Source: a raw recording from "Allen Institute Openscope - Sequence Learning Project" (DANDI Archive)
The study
Head-fixed mice on a running wheel passively watch three 2 s greyscale natural movie clips (A, B, C) during two-photon imaging of four visual cortical areas. Random-order sessions precede and follow training on the fixed sequence A-B-C. The study asks whether cortical neurons come to predict a learned sequence, and whether this is common to several areas.

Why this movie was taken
One of many recordings, not chosen for what it shows; a random-order session with no earlier training on record. Awake female mouse 688426, 141 days, Cux2-CreERT2;Camk2a-tTA;Ai93: GCaMP6f in upper-layer excitatory neurons brightens when a cell fires. Anteromedial visual cortex (AM), 259 µm deep, 34 min into the session. Left: fluorescence. Right: dF/F over each pixel's median in this clip, 0% black to +97% white, so steady brightness is hidden; flickering speckle is noise. 142 frames, 0-59.32 s, about 0.42 s apart, each averaging 4 raw frames; smoothed, motion-corrected by the authors. Pixel 1.19 µm. Onsets (s): grey -1.2, 0.8, 2.8, 4.8, 10.8, 32.8, 36.8, 38.8, 48.8, 52.8, 56.8; A 12.8, 16.8, 20.8, 30.8, 40.8, 54.8; B 6.8, 14.8, 22.8, 28.8, 42.8, 44.8, 46.8; C 8.8, 18.8, 24.8, 26.8, 34.8, 50.8, 58.8. Wheel speed: about 0 until 33 s, then 8-27 cm/s (3 s means).

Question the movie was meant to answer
Which cells change brightness, when, and is there any relation to clips, grey screen or running?

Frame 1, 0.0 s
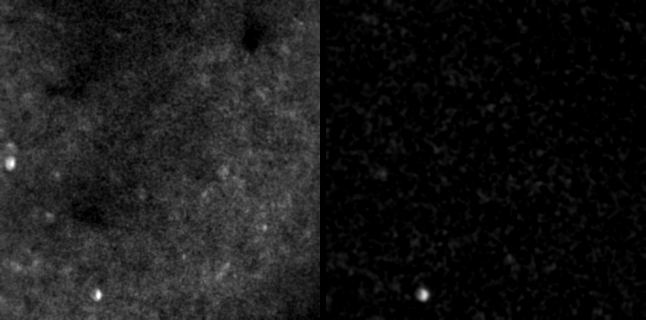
The system is a patch of upper-layer excitatory neurons in area AM, a higher visual area that combines input from V1 and other cortex with signals about behavioural state. When one of these neurons spikes, voltage-gated channels let calcium in and GCaMP6f brightens within tens to hundreds of milliseconds, then fades over roughly a second, so each frame reports recent firing rather than single spikes. Neuropil, the tangle of labelled dendrites and axons, gives the diffuse glow, and the dark gaps are probably blood vessels or their shadows. The random clip order gives these cells little to predict, so this session offers a baseline for later sequence training. Here it can show whether cells follow clips, grey screen or the running that starts near 33 s.

The mouse is now still before a grey screen, and the network is sparsely active. One soma-sized cell stands well above its own median in dF/F, so it has probably fired recently, without any movie clip on screen. A second cell, at the field's edge, is equally bright in fluorescence but dark in dF/F: its calcium or indicator level is simply near its usual value. A third, dimmer cell close to it may be slightly raised, but barely above noise. One frame cannot reveal what drives any of them.

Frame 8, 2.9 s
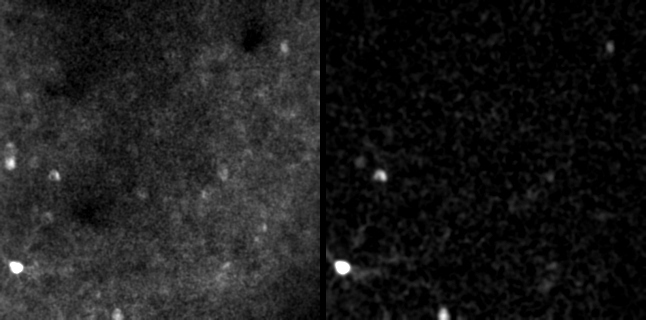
The resting network moves from isolated firing to a loose burst in several cells, with grey on screen throughout and the mouse still. The cell active at the start fades over about a second, so its calcium is being cleared and it has largely stopped firing. By 1.7 s a different soma brightens briefly along with a thin, partly beaded process, probably an axon or dendrite with its own calcium signal; no link between the two is visible.

Around 2.5 s, five scattered somata rise almost together. By 2.9 s the lower-left cell reaches the top of the dF/F scale, which suggests a run of spikes, while the upper-right cell is already fading. The dim cell suspected earlier now clearly fires, its darker centre consistent with a GCaMP-excluding nucleus.

Since the rise appears before the 2.8 s grey onset, itself a grey-to-grey transition, the burst is probably spontaneous, perhaps from shared cortical input or an arousal shift; chance overlap remains possible. The steadily bright edge cell still shows no change.

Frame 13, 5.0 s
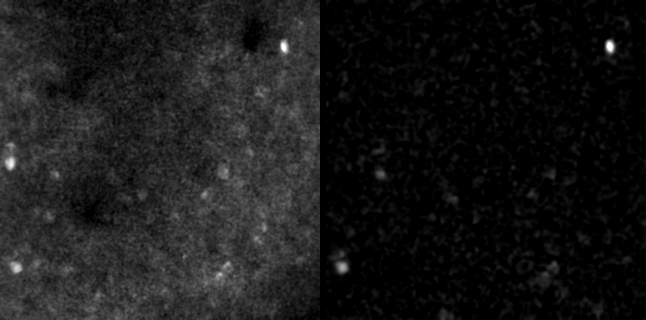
The loose burst breaks up cell by cell, which argues against one sustained drive holding these neurons together. The lower-left cell stays at the top of the dF/F scale until 3.8 s, then dims steadily to a modest glow by 5.0 s. GCaMP6f usually fades faster than this after a few spikes, so the cell probably kept firing before calcium extrusion and buffering won out, although the clipped scale hides its true peak. The cell at the bottom edge fades sooner, while the one with the dark nucleus declines slowly and its dimmer neighbour rises weakly around 3.8-4.2 s.

The upper-right cell, nearly back to its median by 3.8 s, fires again: it jumps by 4.2 s and stays bright at 5.0 s, now without its earlier partners. That jump precedes the 4.8 s grey onset in a still mouse, so it is probably ongoing spontaneous activity or input unrelated to the screen. No group response follows the onset by 5.0 s, though a single later frame is little evidence.

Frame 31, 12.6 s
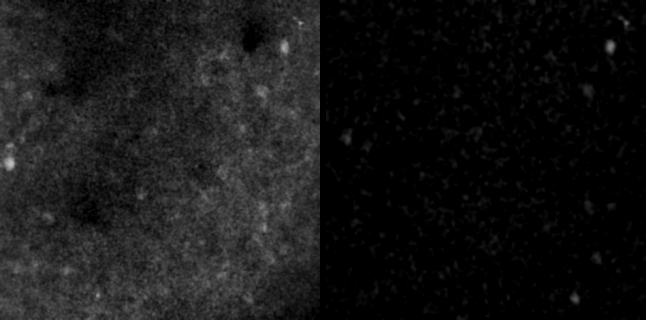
The first movie clips arrive, and AM answers with a changing handful of neurons rather than a shared response. The lower-left cell is near its median by 6.3 s, its calcium cleared under grey, when the beaded process seen at 1.7 s glows faintly again. During B (6.8-8.8 s), the upper-right cell brightens again, a soma at the top flashes at 8.0-8.4 s, and the lower-border cell that was active at 0 s fires strongly by 8.4 s. A lower-right soma is bright by 8.8 s, at the B-to-C change, so late B and early C cannot be separated. During C, it fades from 9.3 s while a soma right of centre fires at 9.3-9.7 s, and the lower-border cell climbs again to a second peak at 10.5 s. Having now fired in grey, late B and C, this lower-border cell shows no clip preference.

After grey returns at 10.8 s, these cells subside, but a soma below the upper-right cell glows at 10.9-11.4 s, and the upper-right cell fires strongly at 11.8 s before fading again by 12.6 s. Firing in both conditions suggests ongoing activity more than clip tuning in that cell. Running is excluded, since the mouse is still.

The edge cell, earlier called steady, now dims, perhaps because its firing has dropped.

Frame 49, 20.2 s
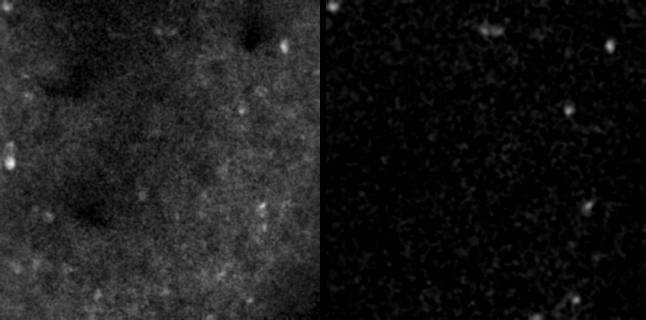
Two presentations of the same clip meet different network states. In the first A (12.8-14.8 s), a right-side soma fires strongly within 0.2 s of onset and clears by 13.9 s, while the upper-right cell falls almost silent, then fires in two separate bursts, at 13.9 s and again at 15.1 s as B begins. A small neighbour with a forked process brightens with each burst. The upper-right cell is near its median 0.9 s into the second A and bright again from 19.8 s in C, which strengthens the view that its activity is not simply clip-driven.

Around the onset of the second A (16.8 s), about eight scattered somata are bright together, several of them for only one or two frames. A few had begun in late B (16.4 s), so the clip change may have boosted activity already under way. During this A, two cells near the upper-right vessel shadow and corner follow, peaking at 18.1 s, one of them elongated at first and rounder by 18.5 s. A top-left cell appears at 16.8 s, reaches full scale by 18.1 s, still in A, and persists into C. A lower-right border soma is active in grey, the second A and C, so it shows no clear C preference.

The left edge cell's dip was temporary; its fluorescence has recovered. The still mouse rules out running as the cause.

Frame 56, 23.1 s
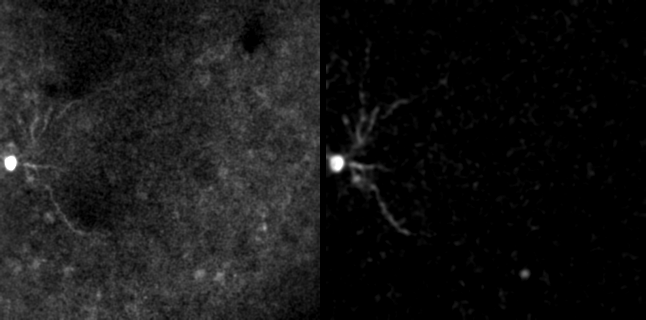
One neuron now fires far harder than anything seen so far. The left edge cell, near its median at 22.7 s, saturates dF/F by 23.1 s, and several branching processes light up with it. They are probably its dendrites, where spikes travelling back from the soma open voltage-gated calcium channels. Soma and branches rise within one frame, which suggests a high-frequency burst rather than a few isolated spikes. Its usual brightness therefore hid a cell able to respond strongly, not a silent one.

Clip B began at 22.8 s, but earlier B onsets brought no comparable event in the frames described, so this could be a rare spontaneous burst. Neighbours do not join it, arguing against a network-wide discharge, and the mouse is still.

Meanwhile the right-side soma peaks in late C, then fades. The upper-right cell fades during A, weakening any A preference, while a lower soma is active by 21.9 s and dims at 23.1 s.

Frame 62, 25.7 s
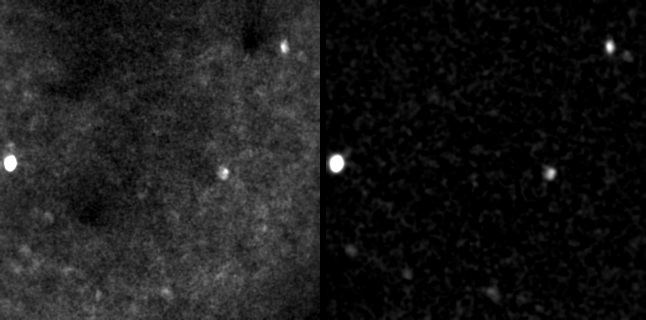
The left edge cell fires a second strong burst, so the first was not an isolated event. After 23.1 s its dendrites dim within two frames, while the soma stays at the top of the dF/F scale. Thin branches usually clear calcium faster because they have more membrane per volume. At 24.8 s the same branches light up again, then vanish by 25.7 s, while the soma looks larger and more saturated than at 24.0 s, probably because calcium from the new burst added to what remained.

The bursts fall near the onsets of B (22.8 s) and C (24.8 s), which makes a transition response worth testing. However, two events cannot exclude intrinsic bursting, and 0.4 s frames cannot show whether the second followed the onset.

An upper-right soma rises from 24.0 s in B and persists into C. A soma right of centre starts faintly at 24.4 s and strengthens during C. A lower soma flickers back briefly around 24.4 s. These staggered times argue against one shared clip response, and the mouse is still.

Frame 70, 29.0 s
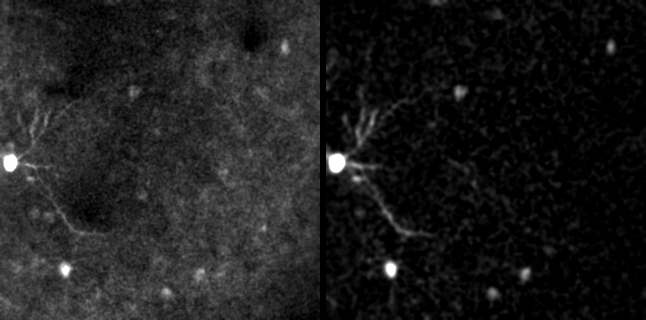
The left edge cell fires a third strong burst. Its saturated soma, shrinking slowly through 28.2 s as calcium cleared, is already larger at 28.6 s with faint traces of the branches, and by 29.0 s the whole tree is relit. B began at 28.8 s, but each frame averages about 0.4 s, so the movie cannot show whether the burst began before or after the clip. The C-to-C onset at 26.8 s brought no relit branches, so the cell does not answer every onset. A response to a change of clip remains possible, as does intrinsic bursting about every 2-4 s.

This time other cells join: a lower-left soma jumps to the top of the scale at 29.0 s, and an upper-central and a lower-right soma rise weakly, with a slight glow of the whole field. Shared input at B onset is possible, but one coincidence is weak evidence.

During the second C, a dendritic tree near the lower border brightens by 27.8 s and is gone by 28.6 s. Its branches converge toward the border, so its soma probably lies outside the field, separate from the bright soma beside it. Other somata fire in turn, and the mouse is still.

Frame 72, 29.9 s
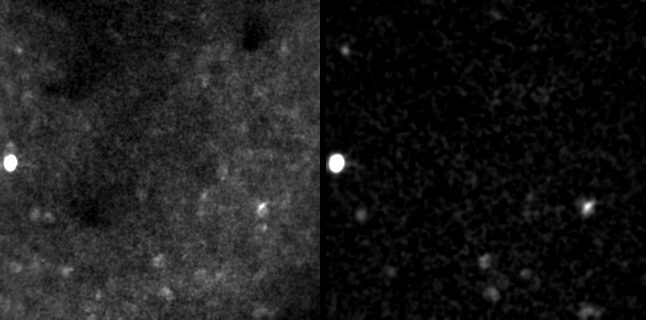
The coincident activity near B onset (28.8 s) dissolves quickly, and other neurons take over while B is still playing. The lower-left soma falls from the top of the scale at 29.0 s to a trace by 29.9 s, and the upper-central soma is gone by 29.4 s. Such quick clearance suggests brief bursts rather than firing sustained by the clip.

The left edge cell's dendrites dim sharply by 29.4 s and are nearly dark by 29.9 s, while its soma stays saturated. This is the third time the branches have cleared first, so lingering somatic brightness is probably residual calcium, though clipping could hide continued spiking.

A soma just below the edge cell peaks at 29.4 s. By 29.9 s, a right-side soma brightens abruptly, and weaker signals appear at the top left, lower centre and lower-right border. These staggered starts fit ongoing activity or tuning to different moments within B; repeats are needed to separate them. The mouse remains still.

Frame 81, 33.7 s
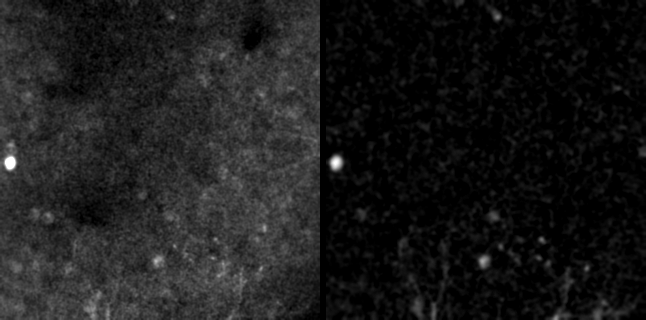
AM falls unusually quiet as A replaces B, then becomes active again around the start of running. B's last active somata fade after 30.3 s, and at 31.1-32.0 s during A almost nothing but the left edge cell stands out. That cell shrinks steadily and loses full saturation by 33.7 s, with no relit dendrites at A onset (30.8 s) or just after grey onset (32.8 s). It is probably clearing calcium, which weakens both a response to any clip change and the suggested 2-4 s rhythm; selectivity for some B and C onsets remains possible.

A soma at the lower border fires strongly at 32.4 s with short processes, before the grey onset, and has largely faded by 33.7 s. A top soma fires briefly at 33.2 s. At 33.7 s, a lower-centre soma joins thin processes and bright puncta across the lower field. The processes are probably dendrites of cells outside the field, and the separate puncta may be axonal boutons or pieces of dendrite crossing the plane. They follow a different course from the tree that lit up at rest at 27.8 s, so other neurons are involved. Arousal as running begins could drive them, but one coincidence cannot show this. The vessel shadow and tissue stay in register, which gives no sign of a large running-related shift.

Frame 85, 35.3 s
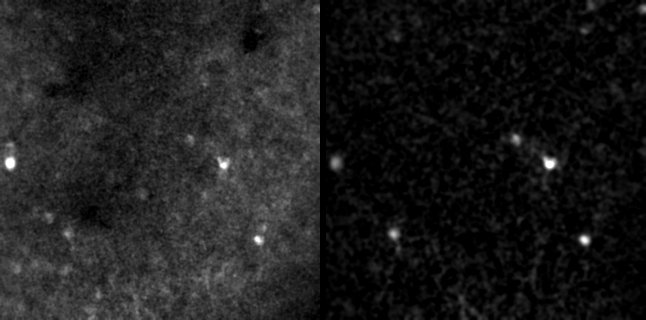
The start-of-running activity gives way to a new set of firing cells around C onset (34.8 s). The dendrites and puncta in the lower field are strongest at 33.7-34.1 s, fade by about half at 34.5 s and are gone by 34.9 s. The lower-centre soma is already fading from 34.1 s as a neighbour fires at 34.1-34.5 s. From 34.1 s the diffuse neuropil glow also rises slightly across the whole field, still under grey, which suggests broader input or arousal rather than a response to C alone.

A lower-right soma, faint at 34.5 s, saturates at 34.9 s and dims slightly by 35.3 s. Its weak rise probably began before C, so the clip may have boosted firing already under way. A soma right of centre goes from a trace at 34.9 s to saturation at 35.3 s, with short stubs that are probably proximal dendrites, while a neighbour and a lower-left soma join. The soma right of centre was silent in the four C clips seen at rest, when only a separate cell beside it glowed, so C alone does not drive it. C combined with running, or running alone, remains possible.

The left edge cell keeps dimming, with no relit dendrites after this grey-to-C change, so C onset alone does not reliably trigger its bursts.

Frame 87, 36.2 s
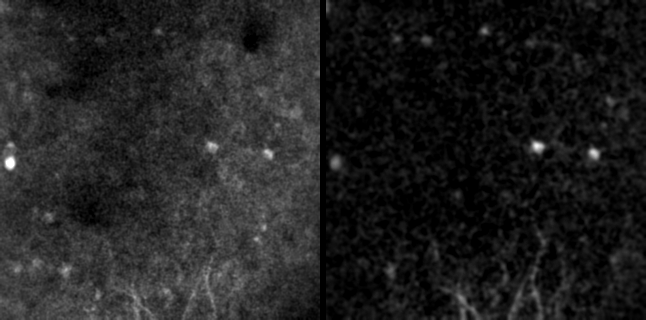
The running network replaces its active cells partway through C and then brightens as a whole. The soma right of centre falls from saturation to a modest glow within one frame and is gone by 36.2 s, while the lower-right and lower-left somata drop almost to their medians by 35.8 s. Two other somata, one beside the faded cell and one further right, appear at 35.8 s and strengthen by 36.2 s; an upper-left cell peaks briefly between.

At 36.2 s the diffuse signal rises everywhere, about 11% above its median, the largest field-wide rise so far, and more somata glow weakly. Neuropil throughout the field probably received a burst of shared input. It comes 1.4 s into C, so it could follow a later moment in the clip, or an arousal change as the mouse runs.

Branched processes in the lower field stand out in the same frame. They follow the same course as the tree that lit up at rest at 27.8 s, and differ from the branches at 33.7 s. The same out-of-field neuron or group has therefore probably become active again, rather than being exposed by running. The vessel shadow keeps its outline, which also argues against a large focus shift.

The left edge cell shows no new burst.

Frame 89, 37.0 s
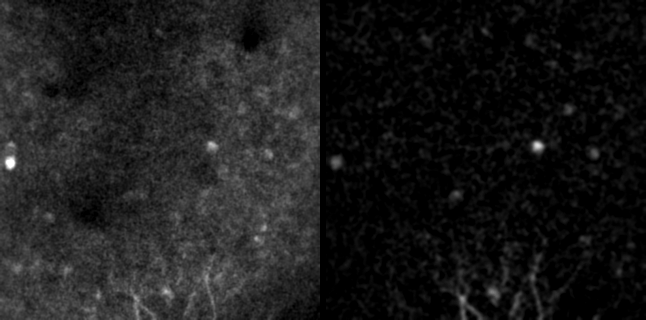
The running network hands over again as C gives way to grey (36.8 s), but part of the change begins during C. The field-wide glow has already fallen by about half at 36.6 s, so grey did not end it. The soma right of centre fires harder until 36.6 s, when faint short processes appear beside it, then dims slightly by 37.0 s. The soma further right is already weakening at 36.6 s and falls to a modest glow, so its decline started before the grey screen. A mid-field soma rises weakly across both frames, while upper-right and lower-border somata appear only at 37.0 s. Clip offset could drive that last pair, but one frame cannot separate this from ongoing activity or running.

The lower-field branches remain visible throughout, although which ones stand out changes: one to the left brightens only at 36.6 s, and a slanting one to the right emerges at 37.0 s as the main fork dims. Because the vessel shadow and tissue stay in register, staggered firing in several cells outside the field explains this better than a shift of the imaged plane, though a small shift cannot be excluded. The left edge cell does not burst at this grey onset.

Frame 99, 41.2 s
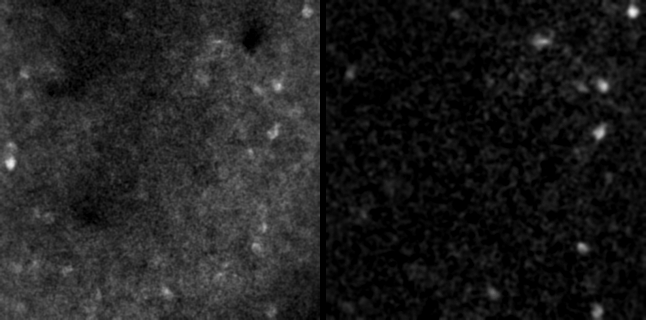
AM goes nearly silent during 4 s of grey, then many cells fire together soon after A begins (40.8 s), the clearest shared onset response so far. Early in the grey, the soma right of centre drops almost to its median by 37.9 s, while the lower-border soma peaks at 37.4 s, stays bright to 38.3 s and clears by 39.1 s. A neighbour to its right glows weakly from 38.7 s, but little else is active through 40.4 s. Running continues throughout, so running alone does not keep these cells firing. The lower-field dendrites have also almost vanished by 37.9 s.

One right-side soma and the diffuse neuropil begin to rise in the frame at A onset. By 41.2 s, several right-side and lower somata and one at the upper left are bright, and the whole field is about 10% above its median, probably from synaptic input to the neuropil. The corner cell and the elongated cell near the vessel shadow are among them. Both also fired in the second A at rest (16.8 s), so A may favour them, and running is not essential for them. Running could still add gain, as in V1, but in AM other work finds that activity on average falls with running during stimuli [PMC8967903]. The preceding grey, by releasing adaptation, is at least as likely a cause. The left edge cell returns to its median and does not burst.

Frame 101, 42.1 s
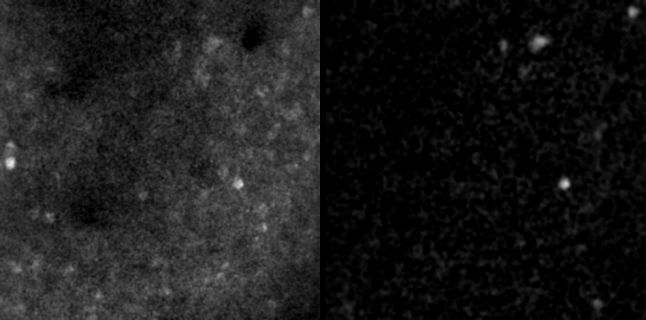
The shared response to A proves transient: while the clip still plays and the mouse still runs, the network narrows from many active cells to a few. By 41.7 s the upper-left and lower somata and the right-side pair have dropped sharply, and the diffuse glow has more than halved, consistent with a brief input volley near onset. Three cells outlast it. The upper-right corner cell, the right-side soma and a streak-like cell near the vessel shadow all strengthen at 41.7 s, so they probably kept spiking.

By 42.1 s the right-side soma falls to a trace in one frame, the corner cell dims, and a soma right of centre goes from undetectable to bright. This late recruit could prefer a later moment in A, or be firing spontaneously. The cell near the vessel changes from a streak to a rounder shape as it fades, just as it did at rest during the second A (18.1-18.5 s). The change therefore needs no running-related focus shift: a bright process or overlapping structure probably clears before the soma. Because this cell and the corner cell fired together in both of these A clips, they are weak candidates for A preference, though other A clips at rest left them silent. The left edge cell still does not burst.

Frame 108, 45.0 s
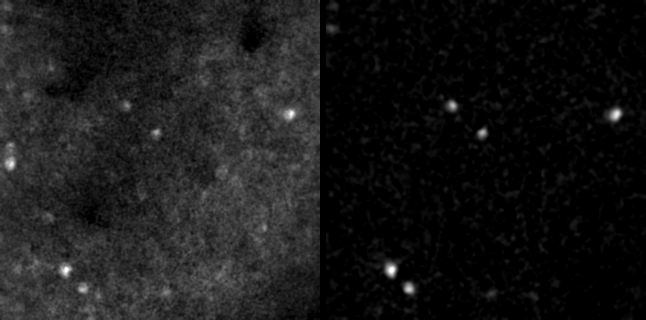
AM passes firing between small groups of cells as A gives way to two consecutive B clips, with no repeat of the broad response to A. In late A, the soma right of centre loses about half its signal by 42.5 s while a near neighbour rises, then peaks at 42.9 s with a short, probably proximal dendrite. Only weak activity remains at 43.8-44.2 s.

Late in the first B, a right-edge and a lower-left soma are suddenly bright at 44.6 s, before the second B begins (44.8 s). Two mid-field somata start faintly in that frame and strengthen by 45.0 s. As each frame averages about 0.4 s, this group's start lies close to the B-to-B change, but B onset probably did not initiate it.

One lower-border soma is bright at both 42.9 and 45.0 s, just after each B onset, and nearly dark between. However, its faint signal at 42.5 s hints that the first rise began in A. The left edge cell bursts at neither onset, further weakening B-onset selectivity, unless running changes its response.

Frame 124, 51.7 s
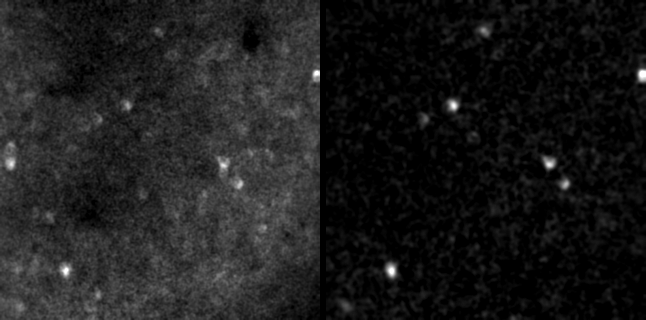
AM goes quiet across repeated B clips and the grey that follows, then several cells fire together about 0.5 s into C (onset 50.8 s). The group active at 45.0 s has collapsed by 46.3 s, while the second B still plays. Around the third B (46.8 s) single cells take turns: the lower-left soma fires again at 46.7 s, a lower-border soma at 47.5 s and a lower-right soma late in the clip. None of the repeated B clips brings a field-wide rise. Reduced responsiveness to a repeated clip is possible, though ongoing fluctuations fit too.

The lower-border soma suspected of following B onset is not bright at 47.1 s, but what appears to be the same cell fires at 50.1-50.5 s in grey, so a B-onset preference is now unlikely. The beaded process seen in grey early in the movie also glows faintly then.

Two lower somata rise at 50.9 s. By 51.3 s a top soma, two somata right of centre and others have joined, and the whole field glows; at 51.7 s a right-edge and a mid-field soma are bright while the glow already wanes. As with A at 40.8 s, a clip followed grey, so recovery from adaptation may strengthen the response. The upper of the two somata right of centre and the top soma also fired in the earlier running C, hinting at clip tuning, whereas the mid-field and lower-left somata were also active in B. The left edge cell shows no burst.

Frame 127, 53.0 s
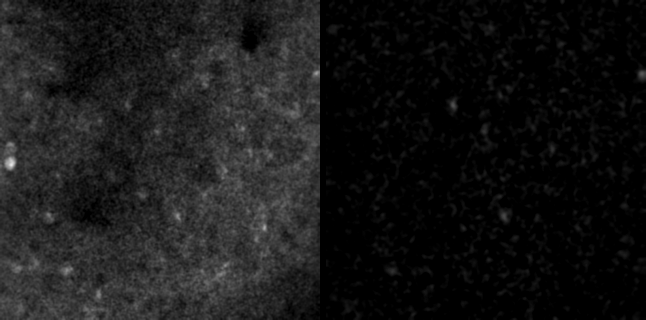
The shared response to C proves as transient as the one to A: the active cells stop firing together while the clip still plays and the mouse still runs. Every bright soma from 51.7 s is dimmer by 52.2 s, and the diffuse speckle has subsided, so the drive was probably a brief volley early in C. The fall precedes grey onset (52.8 s), so removal of the clip cannot have started it.

The cells clear at different speeds. The lower of the two somata right of centre drops almost to its median in one frame, while its upper neighbour, the right-edge cell and the mid-field soma fade over two or three frames. This fits calcium clearance from different peaks, perhaps with a few late spikes.

Recruitment late in C is weak: a ring-like mid-field soma peaks at 52.2 s, and a lower-centre soma appears at 52.6 s, already fading by 53.0 s. AM is then nearly silent 0.2 s into grey, with no visible offset response yet and no left-edge burst.

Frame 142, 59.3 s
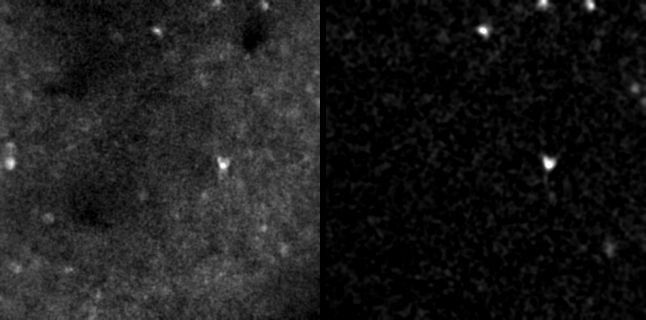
AM returns to near silence in grey and then recruits a new small group about 0.5 s into C (onset 58.8 s). At 59.3 s three somata along the top and one right of centre are bright, the latter with stubs that are probably proximal dendrites, and diffuse signal rises across the field, as after earlier grey-to-clip changes while running. The one right of centre has now fired in all three C clips seen while running, and in no A or B, which makes it the best candidate for a C response. One of the top somata also fired in both earlier running C clips and late in one C at rest, again in no A or B. The other two are new, so part of the group repeats and part varies.

The A before it (54.8 s) drew fewer cells: one upper-right soma is strongly active at 55.1 s, with weak lower-right partners, and the diffuse signal recovers from its low level in grey without a broad burst. A right-edge soma takes over, saturating at 56.0 s and clearing by 57.2 s, when a left-side soma fires in grey. Running and preceding grey therefore do not guarantee a broad response.

In grey at 53.4-54.3 s, a long beaded process lights up, probably an axon with calcium in its boutons. The same process appeared at 1.7, 6.3 and 50.1 s, each time in grey and never clearly during a clip, so its parent neuron may be most active when the movie is absent.

Overall, clip onsets sometimes recruit cells, and running alone sustains none. The left edge cell never bursts again.

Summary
Upper-layer excitatory neurons in AM fire sparsely, and GCaMP6f shows the calcium that their spikes admit. At rest, single cells and small, changing groups took turns: one soma was active at 0 s, five rose together near 2.5 s in grey, and about eight were bright around an A onset (16.8 s). The left edge cell, until then near its usual brightness, burst around 23.1, 24.8 and 28.6-29.0 s, filling its dendrites with calcium. The branches cleared within about a second, while the soma stayed saturated until about 33 s. AM was otherwise quiet at 31-32 s.

Around the start of running, one set of lower-field processes lit up (33.7-34.1 s). A different tree lit up at 36-37 s, the same one that had been active at rest at 27.8 s. At 36.2 s, midway through C, the whole field brightened by about 11%. Grey from 36.8 s brought near silence until many cells and the neuropil brightened within 0.4 s of A (40.8 s); by 42.1 s only a few cells remained. Smaller groups fired together at 51.3-51.7 and 59.3 s, early in C, while consecutive B clips brought small groups without a field-wide rise. Transient drive probably adds to ongoing activity, with partly different cells taking part each time.

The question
Partly answered. The movie shows which cells changed and when, but not reliably why. The best evidence for clip responses is the joint firing and field-wide rise soon after grey gave way to A (41.2 s) or C (51.3, 59.3 s). Across the five grey-to-clip changes during the running period, mean field brightness rose by about 2-10%, against almost nothing between clips. Other recordings from this dataset show the same tendency, including in still mice, so the preceding grey matters and running is not required. A soma right of centre fired in all three C clips during running and in no A or B; a top soma fired in these and late in one C at rest, also in no A or B. They are candidate C cells, with few repeats. Two cells fired together in A at 16.8 s (rest) and 40.8 s (running) but not in the other A clips. Across all cells, repeats of one clip were no more alike than different clips. Grey allows spontaneous firing (0, 2.5-2.9 s) and often near silence (38-40 s). Running does not sustain activity alone; in AM, other work links it to lower average activity during stimuli [PMC8967903]. With one running transition, running cannot be separated from time. Learned sequence prediction is not tested.

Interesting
1. The left edge cell's bursts reached its dendrites, and none was seen during running. Back-propagating spikes or dendritic calcium spikes could explain this; unusual health or indicator load is also possible. Network-wide epileptiform events are known but uncommon in this genotype (one of seven mice) [PMC5604087], and the silence of neighbours at 23.1 s argues against one. I am confident that soma and branches brightened together, but unsure of the cause. Faster imaging with cell-attached recording, over several rest and running bouts, would test it.

2. One long beaded process, probably an axon, lit up at 1.7, 6.3, 50.1 and 53.4 s, always in grey, at rest and during running. Grey filled about a third of the movie, so chance could give this about one time in fifty. Its neuron may fire when the movie is absent, with low to moderate confidence. Following the same axon over the full session would test it.

3. Grey-to-clip changes sometimes recruited many cells, whereas repeated B clips drew little. This could reflect recovery from adaptation, with moderate confidence given the other recordings. Varying grey duration and clip repetition, matched for running and pupil size, would test it and show whether the changing membership exceeds chance.

